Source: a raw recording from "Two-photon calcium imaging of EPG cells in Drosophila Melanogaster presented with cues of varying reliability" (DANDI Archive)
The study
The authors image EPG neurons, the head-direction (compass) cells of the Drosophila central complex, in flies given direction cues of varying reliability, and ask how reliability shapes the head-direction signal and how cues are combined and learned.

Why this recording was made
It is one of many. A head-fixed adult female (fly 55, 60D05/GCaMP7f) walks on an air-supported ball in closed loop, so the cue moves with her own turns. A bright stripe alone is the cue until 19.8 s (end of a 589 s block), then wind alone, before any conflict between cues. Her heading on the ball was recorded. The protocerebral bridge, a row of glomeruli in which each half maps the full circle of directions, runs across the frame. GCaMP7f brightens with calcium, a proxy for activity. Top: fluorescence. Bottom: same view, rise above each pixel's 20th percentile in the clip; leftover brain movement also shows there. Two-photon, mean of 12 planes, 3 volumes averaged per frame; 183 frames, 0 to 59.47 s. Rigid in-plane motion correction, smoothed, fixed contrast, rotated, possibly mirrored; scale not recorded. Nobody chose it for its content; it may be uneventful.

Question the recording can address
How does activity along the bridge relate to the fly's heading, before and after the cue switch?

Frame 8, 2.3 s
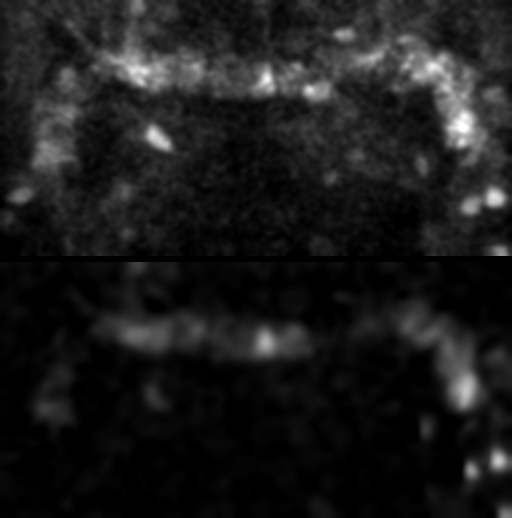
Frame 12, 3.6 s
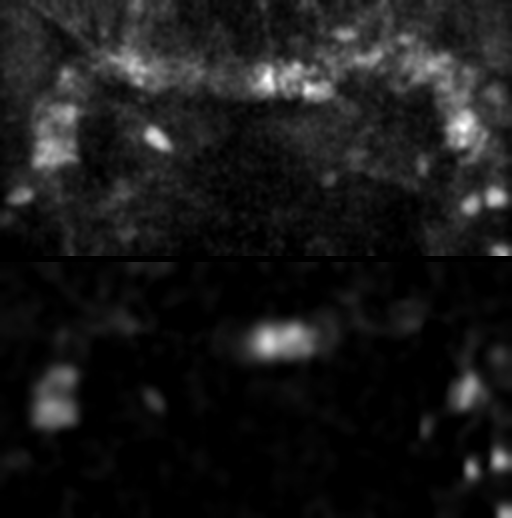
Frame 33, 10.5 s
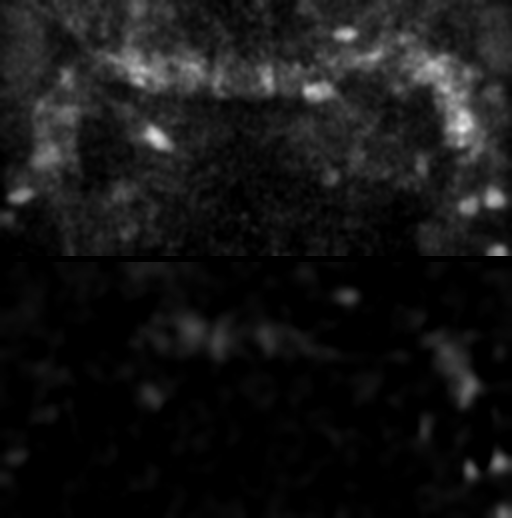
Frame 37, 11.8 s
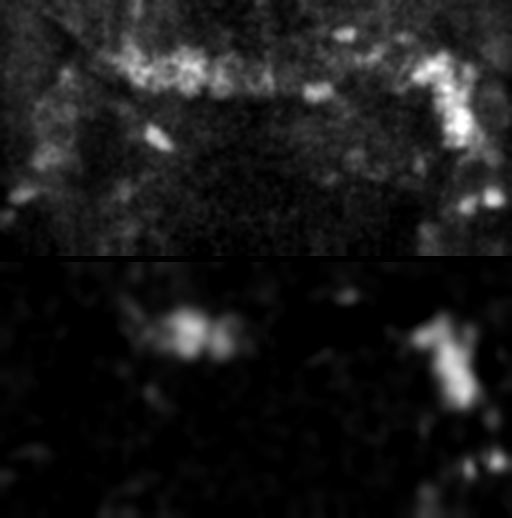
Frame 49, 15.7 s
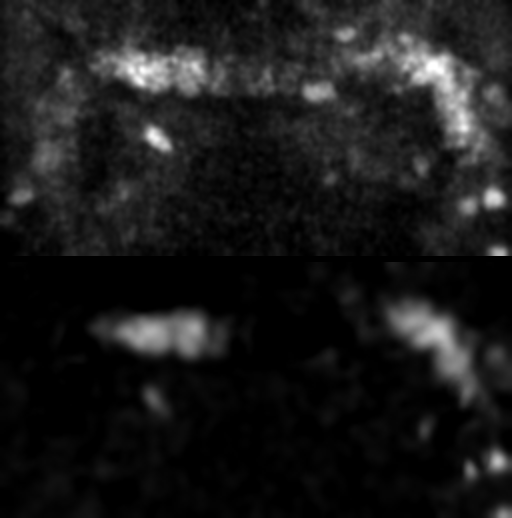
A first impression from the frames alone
During near-stillness the bump ends up and fades at the same map position (the seam) under both cues, at very different headings. Seen: under the stripe the EPG bump reaches the first half's arm and the midline glomeruli by 3.6 s, stays there and dims by 8.5-10.1 s. Under wind it reaches nearly the same place by 42.5 s and dims there by 45.7 s. In both cases the approach is in the same sense around the map. From the notes: recorded heading was about 13 degrees on the first visit and 176-177 on the second, and almost constant each time. Inference: if the bump lost its anchor at random, it need not stop at the same site, so the ring may have a preferred low-energy position (uneven EPG, Delta7 or ring-neuron weights) that shows when movement drive is low. Notes explain the dimming by stillness but do not treat the shared endpoint as a finding. There are only two visits, and the second arrival overlapped a turn, so coincidence is possible.

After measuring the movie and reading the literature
Compass bump's shared resting spot is probably coincidence
A fly's internal compass signal twice sat faintly at the same place while the fly was barely turning, but in the same minute it also rested elsewhere and kept sliding on the second visit, so a preferred resting point is not shown.

EPG neurons hold a bump of activity that should move around the bridge map as the fly turns. The first reader saw the bump dim at one place, the arm and midline glomeruli, at two very different headings, and suggested a favoured resting position.

The decisive test cannot be run here. It needs many still bouts from one fly with forward speed, and I have a minute per fly with heading every 1.5 s. What follows is therefore limited.

The overlap is real, in 2 of 4 still bouts. Mean phase is about 23 degrees in the first visit and 38 in the second, with headings about 160 degrees apart. Phases at arrival agree within about 5 degrees under every normalisation tried. Both visits dim. Brain movement is not the main cause: landmarks are steady in the first visit, and a fixed spot loses about 3% in the second. Averaging of planes and volumes would not create a matching pair of sites.

The place is not an end point. In the second visit the bump slides on from 29 to 57 degrees and then reverses as the fly turns. The other two still bouts average 268 and 310 degrees, although in both the seam site is partly active. One approach is a one-second jump, the other a slow cross-fade. Four bouts at random places would give some pair within 25 degrees 62% of the time. Ends of bouts are no more clustered than time-shifted ones, in this fly (p = 0.27) or pooled (p = 0.58).

Some results go the other way. In 1 of 5 other flies two rests 96 degrees apart in heading end within 3 degrees of phase. Drift was positive in 4 of 4 bouts here. A pooled test for convergence was null, but planted controls show it would miss slow convergence, and in this fly alone it could detect nothing. Nor does a constant offset explain the rests: usable pairs differ by 91 degrees in offset, much as in phase.

The bump-to-heading offset drifted after the stripe gave way to wind, then held at 224-231 degrees while the fly turned 213. Chance overlap during that change is my preferred account, at 70%; what moved the offset is untested. The late offset fits the second visit, but partly by construction, and the first visit misses the later stripe offset by about 53 degrees.

Noorman et al. tested the same idea in darkness, with standing flies, and found no drift to stereotyped positions (PMC11537979). The source paper says the bump is stable in flies that are not moving. A weak bias private to each fly is not excluded.

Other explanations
1. A preferred resting position on the ring, possibly private to each fly. About 8%. For: arrival phases match within about 5 deg; drift was positive in 4 of 4 main bouts (sign test two-sided p = 0.125); other5 pairs likewise. Against: 2 of 4 main bouts elsewhere; visit 2 slides through; no clustering in main (p = 0.27); published test negative. A pooled flow test over 73 still bins is null (p = 0.29). With planted convergence it detects 20 deg per 1.5 s 94% of the time, but 10 deg only 39% and 5 deg only 9%, so slow convergence is not excluded. In main alone (15 bins, p = 0.57) it detects nothing even when planted, so that result is uninformative.

2. One-way drift of a poorly anchored bump, ending when turning resumed. About 19%. For: phase advances about +200 deg from 24 to 46.5 s, against the sense expected from the recorded turning. Against: visit 1 was under the stripe and arrived by a jump. Nozzle position is not in the record, so a slow response to wind cannot be told from undriven drift.

3. Artefact of dim midline glomeruli or brain movement. About 3%. For: midline positions are dim; a fixed spot loses about 16% by 44 s. Against: two sites one map period apart brighten together, visit 1 has no landmark movement, and the result survives normalisation. Averaging 12 planes and 3 volumes could hide depth changes and brief jumps, but would not by itself create a matching two-site pattern.

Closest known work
PMC11537979 (Noorman et al. 2024; opened, passages) is nearest. It compares EPG bump positions before and after standing, defined by zero rotation and translation, in head-fixed flies in darkness, and reports no apparent drift to stereotyped positions, with drifts peaked at zero. Same: question and cell type. Differs: darkness rather than stripe or wind, ellipsoid body, and forward speed measured. What is left as new is only the two visits in this clip under lit and wind cues, which show no clear exception.

PMC12321575 (source; opened, passages): cue-specific offsets; stable bump at rest; shared resting place not examined in the passages found.

PMC5440168 (Turner-Evans 2017; opened, passages): bump amplitude varies with angular velocity. Bears on dimming, not location.

PMC9286743 (opened, passages): model with quasi-continuous attractor; says real bumps may drift through asymmetric connectivity. Theory only.

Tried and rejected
- My earlier draft said 0 of 5 other movies repeat this. A check showed other5 does in part, so it is now 1 of 5.
- My earlier draft took the stable late offset as evidence for ordinary heading coding of visit 2. That is partly circular, so the probability was lowered from 85% to 70%.
- Flow test had no positive control; now run: useful pooled, useless in main alone.
- Stepwise bump change against heading change: slopes -0.34 to -0.64 in main, other4-6, near zero or positive in other2-3; too noisy to measure gain.
- Brightness against turning: positive in main, other2, other3 (p < 0.01), not clear in other4-6. In main, bump amplitude itself does not correlate (rho 0.09, p = 0.59).
- First landmark script failed and was replaced.
- Phase is unreliable in other2 at low amplitude; parts of the right half of other2 and other6 are dark or out of view.

